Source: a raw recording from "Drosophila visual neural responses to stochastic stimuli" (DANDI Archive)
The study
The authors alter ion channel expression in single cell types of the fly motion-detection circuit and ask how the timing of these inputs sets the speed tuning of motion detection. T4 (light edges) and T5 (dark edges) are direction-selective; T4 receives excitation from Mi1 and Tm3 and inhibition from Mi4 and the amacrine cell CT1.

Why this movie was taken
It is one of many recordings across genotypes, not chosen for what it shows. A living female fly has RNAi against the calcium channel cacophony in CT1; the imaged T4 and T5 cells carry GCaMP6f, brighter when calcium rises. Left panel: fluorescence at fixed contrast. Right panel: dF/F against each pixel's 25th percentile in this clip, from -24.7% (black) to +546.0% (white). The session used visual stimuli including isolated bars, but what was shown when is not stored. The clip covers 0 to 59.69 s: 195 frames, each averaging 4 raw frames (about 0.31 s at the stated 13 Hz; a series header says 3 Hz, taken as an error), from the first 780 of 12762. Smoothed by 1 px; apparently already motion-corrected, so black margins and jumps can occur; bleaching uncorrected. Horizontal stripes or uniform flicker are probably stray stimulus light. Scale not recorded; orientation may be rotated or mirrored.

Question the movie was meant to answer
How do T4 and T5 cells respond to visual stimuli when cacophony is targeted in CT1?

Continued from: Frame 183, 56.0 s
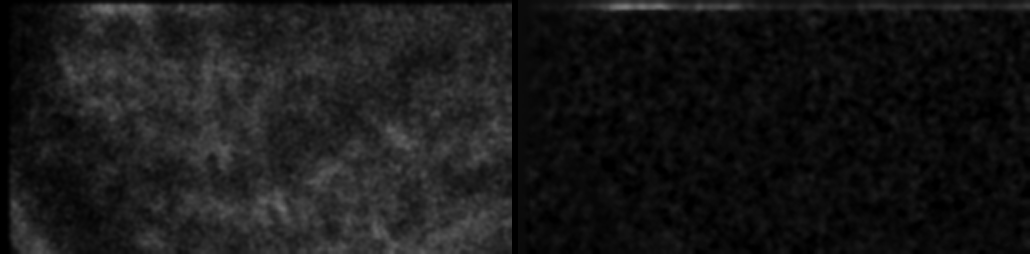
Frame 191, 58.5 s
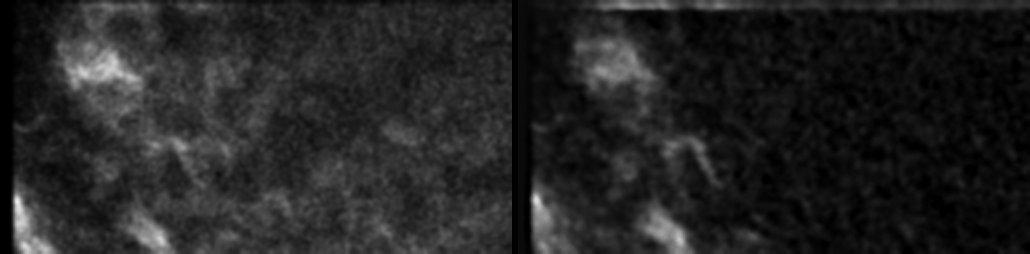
T4 and T5 neurites on the corner side of the neuropil break the silence with a near-joint calcium rise. All sites stay at rest to 57.2 s. At 57.8 s lower terminals are the first to be clearly active, with a faint spot in the upper neuropil and a weak rise in the corner group; by 58.2 s all three are strong, with a hazy signal between them. One frame later the upper spot has become a broad cluster, and a bent neurite between the upper and lower groups has switched on. It lies where the oblique neurite of 33.5 s and the hooked remnant of 35.7 s were, so it is probably one of the same cells.

The growth probably reflects more terminals joining as drive strengthens. A long edge reaching several retinotopic positions at once could produce this; other flies with the knockdown also become active within about a second of this time, so a shared stimulus is likelier than a spontaneous bout. The resting neuropil changes slightly in position or focus, but too little to create so large a rise.

Neurites on the opposite side remain at rest, and no advance across the neuropil is visible yet. With CT1 targeted, these cells still respond strongly and locally after several quiet seconds.

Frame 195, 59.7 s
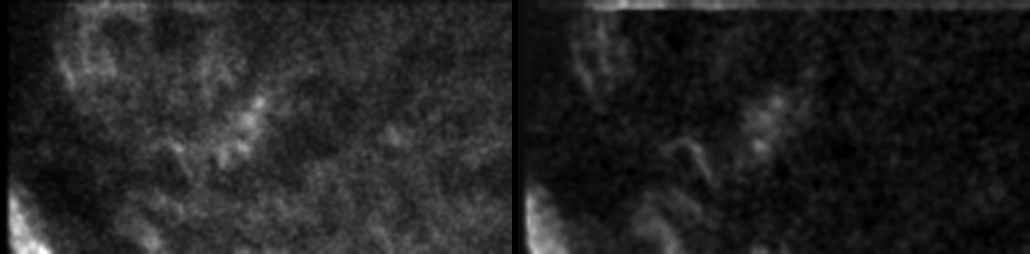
T4 and T5 activity now moves across the neuropil, supplying the advance that was missing at 58.5 s. The upper cluster strengthens to 58.8 s, holds until 59.1 s, then falls within two frames to a few thin, weakly active processes. As it holds, an oblique band of terminals farther into the field rises faintly, becomes a strong row of boutons at 59.4 s and is already dimming by 59.7 s. The tissue drifts slightly the opposite way, so this is real recruitment, as expected if an edge reaches later retinotopic columns; two separate spontaneous bouts would fit less easily.

The bent neurite between them outlasts the upper cluster and fades gradually, while the corner group stays bright, perhaps through longer drive or slower calcium clearance.

With CT1 targeted, cells across the neuropil remain at rest and responses stay local and mostly brief. Whether their timing or direction selectivity has changed remains unanswered without stimulus records and a control.

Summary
T4 and T5 cells detect motion by comparing the timing of inputs from neighbouring visual points. In T4, Mi1 and Tm3 excite, while Mi4 and CT1 inhibit. GCaMP6f reports the resulting calcium, here probably mostly in lobula plate terminals.

After a brief strong burst at 0.3 to 0.9 s, the cells alternated between near-silence (about 3 to 8.5, 17 to 21, 38 to 42 and 52 to 57 s) and sweeps. From 11.1 to 13.2 s activity advanced from the corner side through successive neurites, and it reached the far side by 14.5 s. A sparser sweep ran the same way from 23.4 to 26.8 s. Two more ran the opposite way, a strong one from 32.6 to 35.7 s and a weaker one from about 45 to 48.3 s. A fifth began at 57.8 s on the corner side and was still advancing inward as the clip ended.

Sweeps occur at the same times in two other flies with this knockdown and, as far as its movement allows, in a control fly. A shared moving stimulus is therefore far likelier than spontaneous activity. Responding sites typically stayed above half of their peak for 0.6 to 0.9 s.

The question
Partly. With cacophony targeted in CT1, T4 and T5 cells still give strong, local, brief and repeatable calcium responses that advance across the neuropil in time with a stimulus shared between flies, and most return to rest between sweeps. Obvious runaway or continuous firing is not seen, although dF/F would hide a raised steady calcium level. In the one control fly with strong responses, most sweeps last about as long, but it moves a lot, carries a different driver and is sampled at only 0.3 s, so a change in timing could be missed.

The movie does not show what the knockdown changes. Without the stimulus record, a matched control, proof of knockdown or separation of T4 from T5, neither speed tuning nor direction selectivity can be established.

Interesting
1. The middle group lights in nearly the same pattern at 12.6 and 34.2 s, in sweeps running opposite ways, and one oblique or bent neurite beside it is active near 12.3, 33.5 to 35.7 and 59 s. Nearer the corner, partly different neurites answer the two directions. Perhaps some sites are broadly tuned after CT1 is weakened, or cells of different preference overlap. Sure of the repeat, not of its cause. Test: align to stimulus records and map each bouton's direction tuning in knockdown and control flies.

2. The corner group responds strongly in the sweeps at 12, 35 and 59 s, hardly at 25 s and not at 47 s. Alternate sweeps may carry opposite contrast, so that this region prefers one polarity, as T4 or T5 would. A weak field-wide brightening before the first, third and fifth sweeps, seen in other flies too, may be stray light from a brightening screen and would fit. Low confidence. Test: stimulus records, or labelling T4 and T5 separately.

3. Small tissue displacements are larger during activity (median shift about 2.7 against 0.7 pixels). The fly may move when stimulated, or registration may follow bright neurites. The shifts are too small to create the sweeps or the corner response. Fairly sure of the association, not its cause. Test: record behaviour and register on a calcium-insensitive marker.

